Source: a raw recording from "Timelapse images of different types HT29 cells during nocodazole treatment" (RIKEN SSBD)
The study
HT29 human colon carcinoma cells, which form apical cell-cell junctions poorly, were filmed while microtubules were depolymerised with nocodazole. The seven recordings include DIC, myosin light chain, F-actin and a RhoA FRET biosensor.

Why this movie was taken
It is the knockdown half of a Lifeact pair; the other has no knockdown. Cells here were treated with siRNA against alphaE-catenin, which links cadherin to actin. The archive's titles for the pair are swapped; the condition given here follows the paper and the acquisition name. Grey is Lifeact-EGFP, which labels F-actin; unlabelled neighbouring cells are not visible. Nocodazole dose is inferred to be 10 µM. Spinning-disc confocal, 60x oil, 37 C; single plane or projection is unknown. 33 frames, 2 min apart by the archive's interval, 0 to 64 min from the first frame; 0.108 µm per pixel as shown. Time of drug addition is not recorded; position jumps between frames 3 and 5 (4-8 min) may mark it. Cropped and enlarged 2x, fixed contrast with gamma 0.6, no bleaching or drift correction, so position and brightness changes need caution.

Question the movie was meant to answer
What happens, if anything, to F-actin and cell shape during nocodazole treatment when alphaE-catenin is depleted?

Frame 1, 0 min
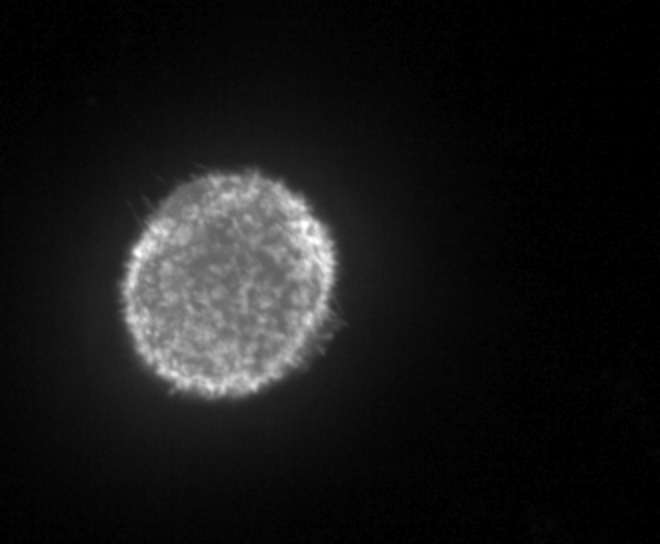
This HT29 cell carries its F-actin mainly in a thin cortex beneath the plasma membrane and in the fine protrusions growing from it. Normally, E-cadherin grips neighbouring cells, and beta-catenin with alphaE-catenin couples it to this cortex, so that myosin II tension can be carried across the junction and strengthen it. HT29 cells already build apical junctions poorly, and the siRNA should weaken that coupling further, although this frame cannot show how complete the knockdown is. Nocodazole adds a push from the other side: in other cells, microtubule loss frees GEF-H1, which activates RhoA and raises actomyosin contractility (PMC7399486). The experiment asks what the cortex does with that tension when its link to cadherin is depleted.

At the start the cell is nearly round, about 25 µm across, with Lifeact strongest along most of its rim. One stretch of margin is already different: smooth, without spikes, and carrying only about 60–70% of the average rim signal, so the cortex is not uniform before anything happens. Short spikes bristle elsewhere, and longer thin ones, probably filopodia or retraction fibres, extend at two opposite edges. The mottled mesh and puncta inside are probably microvilli or small folds on the surface, with cortical actin beneath. I see no thick stress fibres and no tight contractile ring. Unlabelled neighbours may touch this edge, so its roundness does not prove isolation. The drug has probably not yet been added.

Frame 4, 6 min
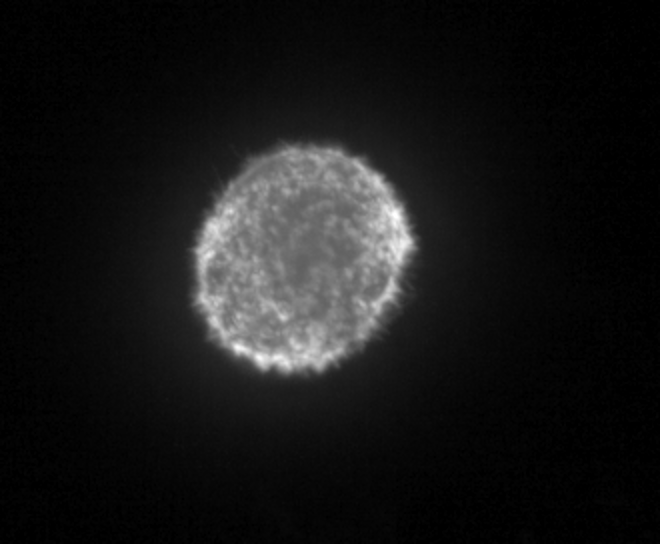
The cell keeps its cortex and overall shape while rebuilding the actin on its surface. It is still about 25 µm across, its Lifeact-rich rim broken only by the smooth, dim stretch present from the start, and no ring draws inward, so there is no sign yet of a contractile response. Its displacement, about 6.5 µm between 4 and 6 min, carries the whole outline along unchanged. That fits a stage or dish shift, perhaps from drug addition, rather than migration.

The mottled interior keeps only part of its pattern over 2 min and little of it by 6 min. This suggests turnover or movement of microvilli and small folds within minutes, as expected where actin continually polymerises and disassembles. By 4–6 min the mesh over the cell centre has lost contrast and carries fewer bright puncta, and the longer protrusions at the two opposite edges are sparser, while short spikes persist around most of the margin. Surface actin may be starting to reorganise, but a focus change with the shift could produce the same picture, so I would not credit nocodazole yet.

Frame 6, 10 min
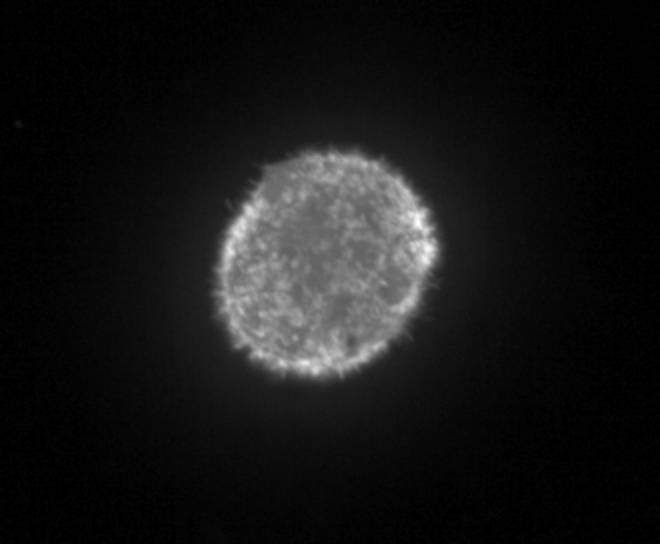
The cell now lets its weakest stretch of margin move outward. The smooth, actin-poor arc that has been present since the first frame spreads into a dim, even sheet that ends in an angular corner by 8 min and still does at 10 min. The sheet's straight edge suggests a thin lamella under tension, perhaps pinned to the substrate or an unseen neighbour. A bleb would usually be rounder, though a fold brought into focus remains possible. Beside it, the adjacent rim looks brighter and more continuous by 10 min, so the contrast between strong and weak cortex sharpens.

Elsewhere the cortex holds steady: the cell stays about 25 µm across, spikes persist, and no ring draws inward. Small surface actin structures still rearrange between frames, but an actin-poor patch about 2–3 µm wide inside the opposite rim persists, so some larger domains outlast the fine texture. The whole cell shifted about 2.6 µm, mostly by 8 min, with little change of outline beyond the new corner, again more like displacement than crawling. Nothing yet separates a nocodazole response from ordinary edge dynamics.

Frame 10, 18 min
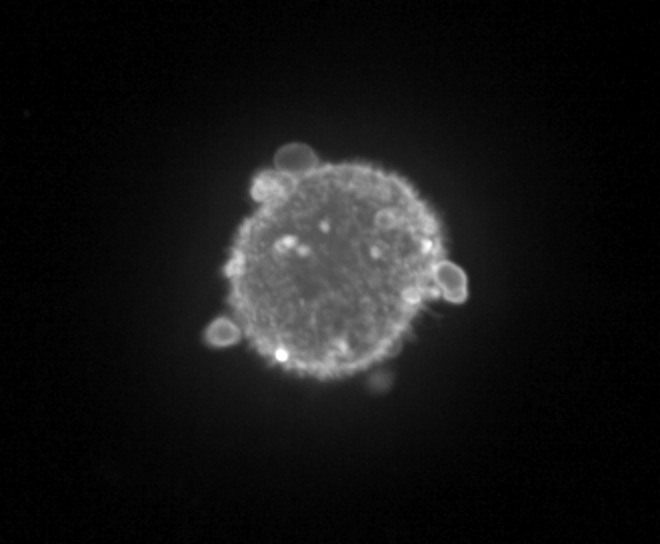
The cell has begun to bleb, the first clear sign that its cortex is being overloaded. At 14 min a rounded bulge replaces the dim sheet and a small one appears across the cell. By 16 min only compact, actin-bright knobs remain near those sites while new blebs form elsewhere, and by 18 min blebs up to about 5 µm long stand at several points around the margin. Rings and bright spots over the cell face are probably blebs seen end-on.

The dim, thin-rimmed bulge is probably newly inflated membrane with little cortex; bright-rimmed ones have reassembled actin, and the bright knobs are probably retracted blebs. The body becomes slightly rounder and its central mesh loses contrast up to 14 min, beyond the general fading of Lifeact, fitting raised cortical tension. Nocodazole-driven RhoA and myosin II activation is the likely cause. In endothelial cells another microtubule-depolymerising drug starts blebbing within a similar 10–15 min, through GEF-H1, Rho and myosin (PMC7339229), though Lifeact measures none of these, and light damage or early apoptosis could also cause blebbing. The earlier "lamella" was more likely a weak, actin-poor cortical patch or early bleb: the first large bleb opened where the rim had been dim since the start.

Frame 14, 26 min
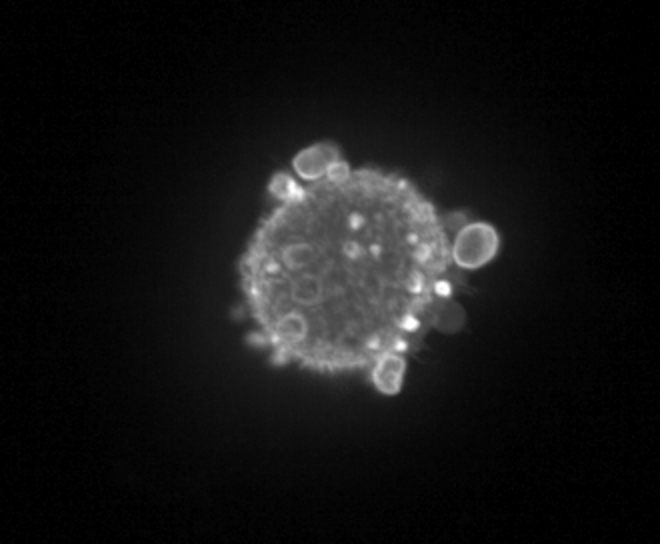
The cell is now in sustained blebbing, with its cortex repeatedly failing and repairing itself. The set of blebs is largely replaced every 2 min: at 22 min many sites hold compact, Lifeact-bright knobs, probably retracted blebs, and by 26 min bulges up to about 5 µm wide stand out again. Dim, even bulges beside bright-rimmed ones suggest different stages of one cycle: pressure lifts the membrane, actin reassembles beneath it, then myosin probably pulls it back. In other cells inflation takes about half a minute and retraction one to two minutes (PMC7339229, PMC4632591), so I cannot track single blebs here.

Blebs recur mostly in the same two broad regions, on opposite sides of the margin, suggesting weaker cortex or attachment there, yet rings over the face show that failure is widespread. The body does not narrow measurably, but it rounds up, from about 26 by 23 µm at 18 min to about 25 by 24 µm, as expected when cortical tension rises evenly around a cell. This continued repair argues against simple lysis, but not early apoptosis. Any role for alphaE-catenin loss needs the control.

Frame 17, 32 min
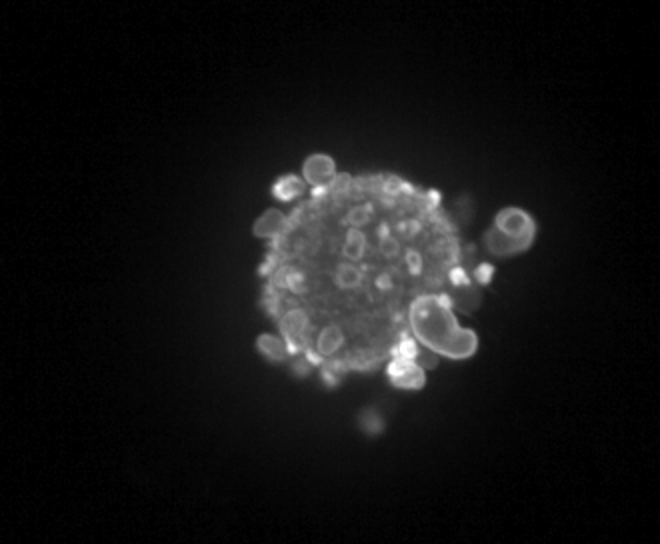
The cell is blebbing more extensively, and some blebs now reach farther before retracting, or do not retract fully. Bulges and Lifeact-bright knobs now also occupy stretches of margin that mostly carried short spikes at 26 min, and by 32 min more rings cover the cell face. The two favoured regions still produce the largest blebs, so cortical failure has spread without becoming uniform.

At 30 min a thin-rimmed bulge sits beyond a bright knob, probably a new bleb breaking through a partly retracted one. By 32 min one actin-rimmed bleb is bent, two-lobed and about 9 µm long, consistent with renewed expansion or two overlapping blebs. Another lies roughly 3 µm outside the body; its neck may be out of plane, so I cannot call it shed.

The body stays near 24 µm with its cortical mesh intact, so blebbing has escalated without visible collapse. Sustained pressure from myosin contraction is the likely driver, but more persistent, distant blebs also keep apoptosis possible.

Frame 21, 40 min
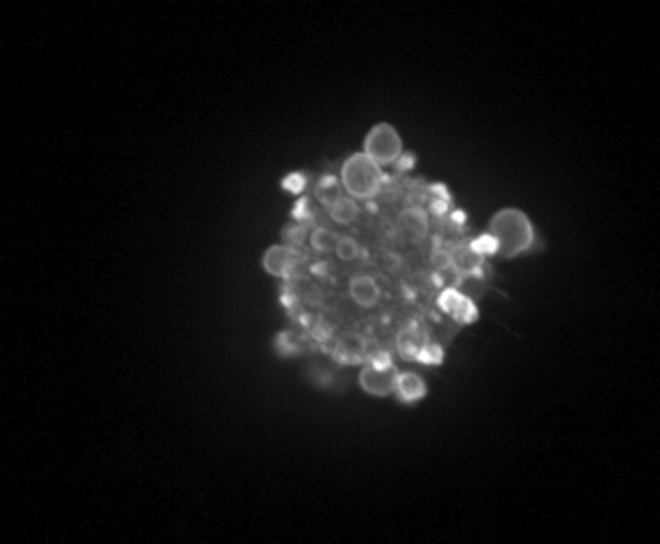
The cell is still cycling its blebs, and the largest ones do retract. The two-lobed bleb of 32 min shrinks to a compact, bright-rimmed remnant by 34 min and a dense Lifeact knob by 36 min, with a dim bulge beside it. A bleb about 8 µm long occupies that region at 38 min, then gives way to a bright, crumpled knob by 40 min. Actin concentrating as each bulge shrinks fits actomyosin pulling it back, with myosin inferred, and the site probably failing again soon afterward. This weakens my suggestion that far-reaching blebs retract incompletely, although individual identity across 2 min gaps is not certain.

The distant bleb's region also alternates: an 8–9 µm bleb at 36 min is a crumpled bright body by 38 min, so I see no clear shedding. Blebs and knobs now crowd most of the margin, breaking up the smooth rim; the body is still about 24 µm across, its true edge increasingly hidden beneath them. On one side a thin, straight-edged actin sheet shows beyond the knobs at 40 min, with fine fibres running out from it. It is probably the adherent edge, held by retraction fibres while the cortex above it blebs. Repeated repair favours sustained contractility over terminal fragmentation, but apoptosis is not excluded.

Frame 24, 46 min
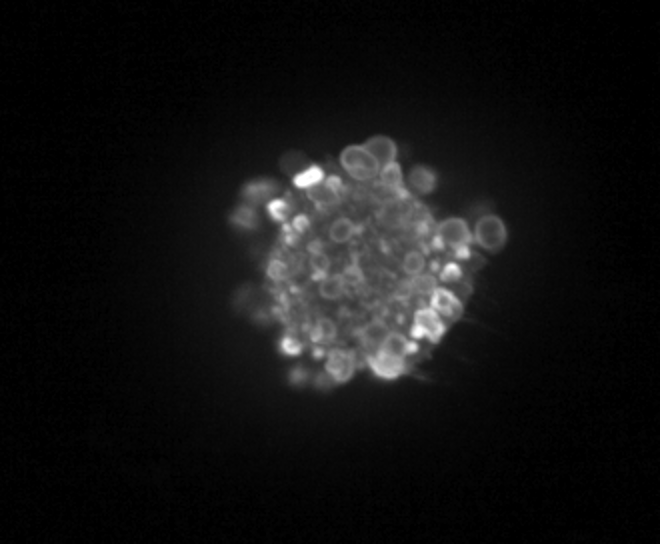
The cell now shows a bleb's retraction phase most clearly: an actin coat closes down on the bulge and compacts into a knob. One elongated bleb, about 9 by 5 µm with a thin Lifeact rim at 42 min, keeps its orientation as it shrinks to about 5 µm with a bright rim at 44 min and a dense, 3–4 µm rod at 46 min. A rounder neighbour, about 5.5 µm wide, likewise becomes bright-rimmed and then a small knob. So the largest blebs can be followed after all, and their retraction takes about 4 min, slower than the roughly 2 min reported for drug-induced blebs in endothelial cells (PMC7339229).

The coat is probably pulled in by myosin. Brightening may reflect new actin assembly, but packing the same actin into a smaller area would also raise Lifeact signal. A dim, actin-poor bulge beside the rod at 46 min suggests that pressure soon escapes nearby. The opposite margin inflates and crumples out of step, so cycles remain local. The body stays near 23 µm, and the fibres and the thin sheet they spring from persist, suggesting continued cortical repair and partial attachment.

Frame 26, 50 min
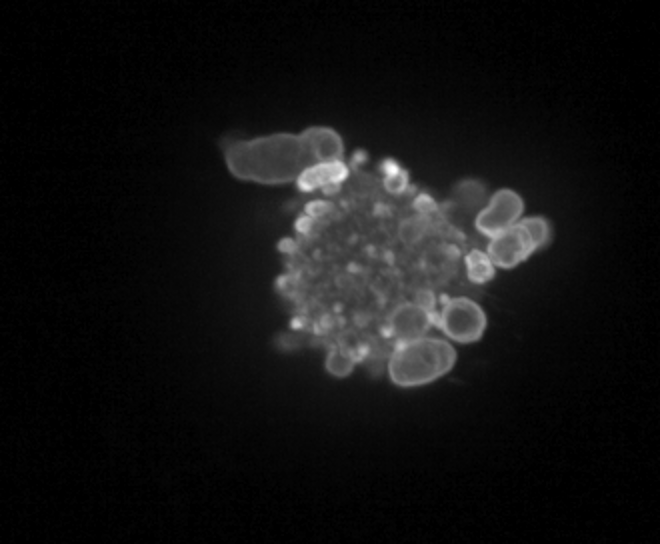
The cell is concentrating its blebbing into fewer, larger outbreaks, with a new longest one. Beside the actin-dense rod, where a dim bulge sat at 46 min, a thin-rimmed bleb about 10 µm long stands by 48 min. At 50 min a lobed, thin-rimmed protrusion reaches about 12 µm, with a bright, compact body about 5 µm long at its base. The 48 min bleb has probably compacted into that body while fresh membrane lifted beyond it, though a single bleb that kept growing is possible.

Near the fibres, two bright knobs at 48 min give way to blebs about 5 and 7 µm across, so repaired cortex soon fails again. Before that, at 48 min, a thin straight-edged sheet 2–3 µm wide lay exposed between the knobs and the fibres, probably the still-adherent edge of the cell. Inner arcs in some blebs may be older actin coats left behind by re-expansion, or overlapping blebs.

Meanwhile rings on the cell face and opposite margin mostly become small knobs. Large blebs may be relieving pressure elsewhere, though focus could contribute. The body is about 22–23 µm at its narrowest.

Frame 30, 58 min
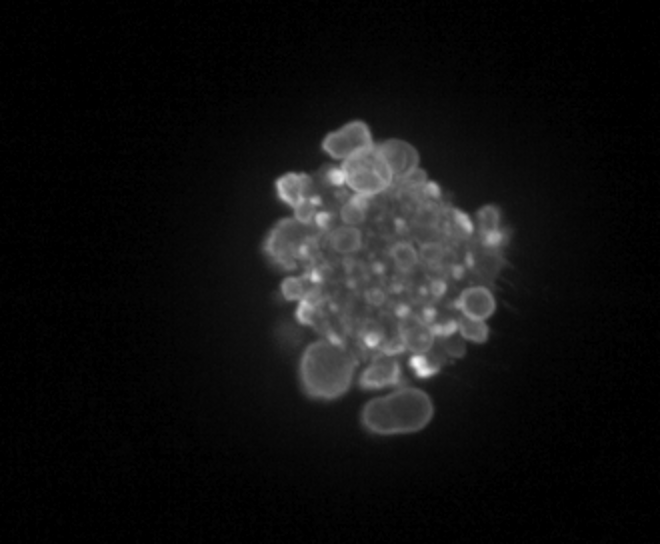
The cell is blebbing across nearly its whole surface again, so the concentration into fewer, larger outbreaks I described at 50 min was transient. The 12 µm protrusion is gone by 52 min, replaced by blebs up to about 7–8 µm, while the bright body at its base shrinks to about 3–4 µm. It probably retracted, though it could have swung out of plane. New blebs then open along the previously knob-lined margin and over the cell face.

The region below the fibres shows the cycle well: the large blebs of 50 min become dense Lifeact knobs by 52 min, re-inflate by 54, crumple by 56, and by 58 a thin-rimmed, two-lobed bleb about 8 µm long stands outside a crumpled remnant. That suggests local repeats near 4 min, although 2 min sampling could hide faster ones.

The cortex evidently still rebuilds and contracts, with myosin inferred. The fibres and their thin basal sheet persist, suggesting partial attachment, and I see no clear shedding or collapse.

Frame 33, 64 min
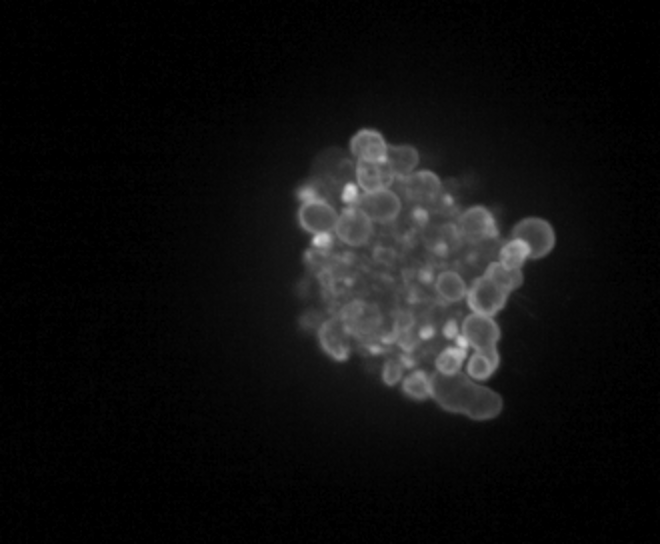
The cell ends the recording still blebbing vigorously, with its failure sites redistributed rather than exhausted. One dim, thin-rimmed bleb, about 7 by 8.5 µm at 60 min, shows the cycle: it is bright-coated and about 5.5 µm by 62 min, and by 64 min only small knobs and a faint bulge remain nearby. Inflation within 2 min and retraction over about 4 fits fast pressure release, then slower actin coating and probable myosin pulling.

The margin beside the fibres, mostly spared at 58–60 min, opens into large blebs by 62 min and is lined with them by 64 min, ending in a thin-rimmed, two-lobed one about 7–8 µm long. Blebs now cover the thin basal sheet, and the fibres are fewer and fainter, perhaps as adhesion weakens or focus changes. There, a compact knob carries a new thin-rimmed bleb. The opposite margin becomes quieter.

The body is about 21 µm at its narrowest, its cortex still rebuilding, without clear collapse. Microtubule loss raising RhoA–myosin contractility remains the likely driver, but apoptosis and light damage stay possible. This cell shows widespread blebbing instead of a coherent contractile ring; whether alphaE-catenin loss matters requires the control.

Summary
Cell shape here depends on a contractile actin cortex attached to the membrane; when pressure overcomes local attachment or cortical strength, a bleb inflates, regains actin and retracts. At 0–6 min this HT29 cell was nearly round, about 25 µm across, with a Lifeact-rich rim, short spikes and a fine, changing surface mesh. One stretch of rim was smooth and actin-poor from the first frame and spread into an angular sheet by 8–10 min. The first large bulge opened there at 14 min, and blebs stood around the margin by 18 min.

Blebbing became sustained by 26 min and more extensive by 32 min. The 42–46 min frames best show repair: a 9 µm thin-rimmed bleb gains a brighter coat and compacts into a dense rod in about 4 min. A protrusion reached about 12 µm at 50 min, then blebbing spread again until 64 min. Beneath it, a thin actin sheet with fibres kept one edge apparently attached (40–60 min). Nocodazole probably drives the blebbing through RhoA and myosin II, neither visible here; another microtubule-depolymerising drug does so in endothelial cells (PMC7339229). Continued repair argues against lysis, but apoptosis and light damage remain possible.

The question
The movie answers partly. In this siRNA-treated cell, F-actin went from a cortex with spikes, even except at one patch (0 min), to repeated assembly around blebs and compaction in knobs (18, 32, 50 and 64 min). The outline became heavily lobed. I saw no coherent contractile ring or stable junctional actin belt.

The no-knockdown cell behaves differently. It starts polygonal, grows a fringe of fine actin protrusions along two edges from about 14 min, spreads somewhat, and forms only occasional small blebs, about 2–3 µm wide, through 64 min. Its Lifeact signal fades at least as much, which makes light damage alone a weaker explanation. This fits depleted alphaE-catenin leaving tension without a junctional anchor. But it is one cell against one cell: drug timing is unrecorded, unlabelled neighbours hide any junctions, focal plane and attachment may differ, and knockdown was not measured here. Many cells and a rescue would be needed.

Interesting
1. The largest circle that fits inside the cell outline shrinks from about 23 to 21 µm, while the total silhouette, blebs included, grows from about 485 to 570 µm². If the body were spherical, that would be roughly a quarter less body volume. Cytoplasm may simply move into blebs, or the cell may change height. Knobs hide the true edge, so the narrowing is moderately certain and the volume loss is not. Test with z-stacks and a cytoplasmic volume dye, alongside a caspase reporter.

2. New blebs repeatedly emerge beside or beyond compacted remnants (30, 48–50, 58 and 64 min), and the first large one arose at a patch already poor in actin. Repaired or thin cortex may attach poorly to membrane, or contracting coats may raise local pressure. I am moderately confident of the recurrence. Test with imaging every few seconds of membrane, ezrin and myosin, and with constitutively active ezrin.

3. Short spikes and the fine mesh become less evident as blebs crowd the surface. Microvilli and folds may supply bleb membrane, or their actin may be reused. This is tentative, because focus could contribute and total Lifeact signal halves over the movie. Test with a membrane marker in z-stacks, scanning electron microscopy, and myosin inhibition to see whether spikes return.

